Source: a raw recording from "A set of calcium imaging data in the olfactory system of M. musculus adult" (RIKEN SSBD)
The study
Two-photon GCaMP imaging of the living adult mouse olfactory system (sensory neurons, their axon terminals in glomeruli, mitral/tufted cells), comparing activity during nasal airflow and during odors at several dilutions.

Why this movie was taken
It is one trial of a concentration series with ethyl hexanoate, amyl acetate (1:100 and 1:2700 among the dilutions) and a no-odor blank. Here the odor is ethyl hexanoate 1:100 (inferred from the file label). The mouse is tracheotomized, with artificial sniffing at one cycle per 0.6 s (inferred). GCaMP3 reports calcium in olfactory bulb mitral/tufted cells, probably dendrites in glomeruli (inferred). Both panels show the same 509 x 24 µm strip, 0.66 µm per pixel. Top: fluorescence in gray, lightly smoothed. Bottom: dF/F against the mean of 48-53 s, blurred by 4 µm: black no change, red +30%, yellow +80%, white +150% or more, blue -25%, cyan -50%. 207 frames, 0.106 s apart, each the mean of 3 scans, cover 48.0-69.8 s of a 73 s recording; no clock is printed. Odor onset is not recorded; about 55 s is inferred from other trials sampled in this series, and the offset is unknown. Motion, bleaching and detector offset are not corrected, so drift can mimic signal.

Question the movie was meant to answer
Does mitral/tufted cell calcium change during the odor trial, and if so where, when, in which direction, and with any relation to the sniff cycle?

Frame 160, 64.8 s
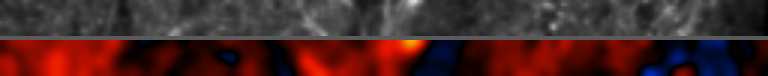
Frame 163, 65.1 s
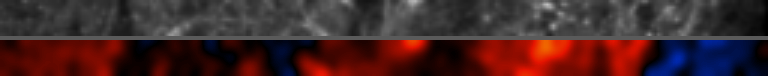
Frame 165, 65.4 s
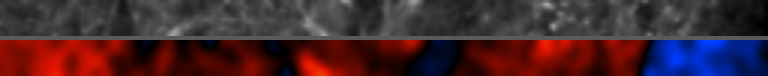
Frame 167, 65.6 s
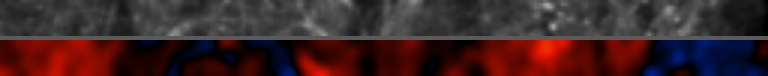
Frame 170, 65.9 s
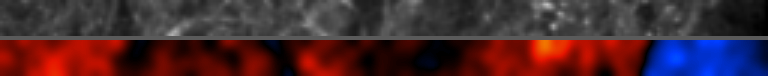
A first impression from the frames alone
A raised territory drops below its baseline as odor responses end, while keeping its sniff rhythm. Seen: the territory is about 20-35% above its mean near 60 s and about 10% above at 64.2 s. It falls below the mean from about 64.7 s, with troughs near 25-28% below by 67.8 s, and still cycles. The change stops at a sharp border with the middle stretch, which stays raised. In the gray panel a linear process in this territory becomes less distinct as it dims, while at least one punctum remains. From the notes: the blank shows no such sunken baseline. Inference: this could be an off-suppression through delayed inhibition, an after-hyperpolarization, or fatigue of airflow input. Focus drift is a serious rival because a structure fades.

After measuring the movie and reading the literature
Excited odor patch falls below rest afterwards
In one trial with a strong odor, a patch of mouse olfactory bulb output fibers went from about 40% brighter than rest to about 30% dimmer while most neighbors stayed bright; in three trials with the other odor or a weaker dose, the same patch was dimmed while the odor was on.

What is missing comes first. This is one event in one trial; there is no repeat at the dose, no valve record, no sensory-axon signal, and the movie ends before recovery. The cause is therefore untested.

What is seen is firm. The territory at the right end of the strip, which has a strong sniff-locked signal before odor, rises to about +40% from 57.7 s, returns to baseline near 64.4 s and reaches about -31% at 67 s. Troughs and peaks of the sniff cycle both sink. The cycle continues at about 60% of its amplitude. The change ends at a sharp border, beyond which the middle stretch stays about 33% raised. Focus drift does not fit: the dim image is the baseline image times 0.67-0.75, r about 0.985, moved at most one pixel. Averaging, blur and detector offset cannot make it.

The other movies change the meaning. In 3 of 3 other odor trials the same territory is dimmed by 23-39% during the odor, without prior excitation, and recovers largely or fully after about 62 s. The blank stays within -11% to +7%. Being pushed below rest is thus this territory's usual odor response; ethyl hexanoate 1:100 is the exception that excites it. The leading inference is that the dip is this ordinary suppression, showing once excitation ends while neighbors remain active (about 0.45).

Several measurements speak against a confident choice. If residual odor simply replayed the low-dose state, the other territories should match it; only 3 of 5 signs do. The left territory undershoots to -14% after a strong response at 1:2700, as sensory fatigue would predict. Yet 6 of 9 strongly excited territory-trials do not undershoot, and this moderately excited territory dips most. The phase advance is already present during excitation and absent in the 1:2700 suppression. Fatigue (about 0.30) and off-inhibition (about 0.15) remain open.

The likely source paper (Iwata et al. 2017) could not be read, and its concentration figure may include this trial. The nearest paper opened reports that about 10% of mitral/tufted glomeruli switch from suppression to excitation with rising concentration (PMC11908152). What is left as new is one territory passing from excitation to below baseline within a trial, seen once. It is a new case of a known kind, testable with repeated, timed odor at intermediate dilutions.

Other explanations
1) Fatigue or adaptation of sensory input, lowering the airflow-driven signal after strong drive (about 0.30). For: the dip follows excitation directly, sniff amplitude is reduced, and the left territory undershoots to -14% after +213% at 1:2700. Against: 6 of 9 strongly excited territory-trials do not undershoot, including the left (+226%) and middle (+217%) ones in this trial; P was only moderately excited (+43%) yet has the deepest dip; P dips without excitation in 3 of 3 trials; it is already recovering within about 3 s.
2) After-hyperpolarization or inhibition specific to odor end (about 0.15). For: follows the end of excitation at once. Against: starts about 2.5-3 s after presumed offset, lasts over 4 s; P shows no off-dip in the 3 other odor trials (it recovers). Slow clearance could explain the delay.
3) Focus drift or motion (about 0.02). Against: one multiplicative factor, r 0.985, shift at most 1 px, sharp border, neighbor raised.
4) Bleaching or baseline choice (about 0.02). Against: blank ends at baseline; recovery begins.
5) Hemodynamic absorption or detector offset (about 0.02). Against: follows one territory border; offset subtraction deepens the dip.
The remaining 0.04 is unassigned.

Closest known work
Nearest opened: PMC11908152 (passages): mitral/tufted glomeruli in awake mice; 92 of 915 (10%) are 'decreasing-increasing', suppressed at low and excited at high concentration. Same: the sign change of P between 1:2700 and 1:100. Differs: measured during odor across trials. Left as new: one territory passing from excited to below baseline within a single trial, seen once.
PMC8059884 (passages): glomerular glutamate signals suppressed in 7.2% and biphasic in 3.5% of pairs; mitral/tufted suppression mostly accompanies loss of excitatory drive. Same: biphasic responses in glomeruli. Differs: glutamate reporter; suppression scored only until 0.5 s after offset.
PMC3578271 (passages): juxtaglomerular neurons with OFF responses or inhibition during odor that ends rapidly at offset. Differs: interneurons, opposite order.
PMC4585128 (passages): reduced glomerular responses for minutes after 30 s odor, of peripheral origin. Same: after-effect. Differs: evoked responses, not resting level.
PMC7335155 (passages): inhibitory responses and antagonism in sensory neurons.
PMC13116878 (not opened): basal glomerular activity map, partly airflow-driven.

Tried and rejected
Focus or motion: rejected by registration and a one-factor fit; the same fit gave r 0.84-0.90 where patterns did change, so it can detect a changed image. Bleaching and saturation: rejected. 'Only sniff peaks are lost': rejected, troughs fall too. Detector offset: cannot create the dip. Replay of the 1:2700 state: not supported, 3 of 5 signs. My earlier statement that no other territory undershoots after excitation would be wrong: 2 other territory-trials do. Processing: 3-scan averaging (0.106 s) blunts a 0.6 s cycle equally in all windows and cannot make a 4 s dip; the 4 um blur affects border width only, and the gray-panel measurement does not use the dF/F map. The strip and the 48-69.8 s excerpt hide recovery and any earlier slow trend; 8-bit display limits precision. Literature searches gave no closer case.

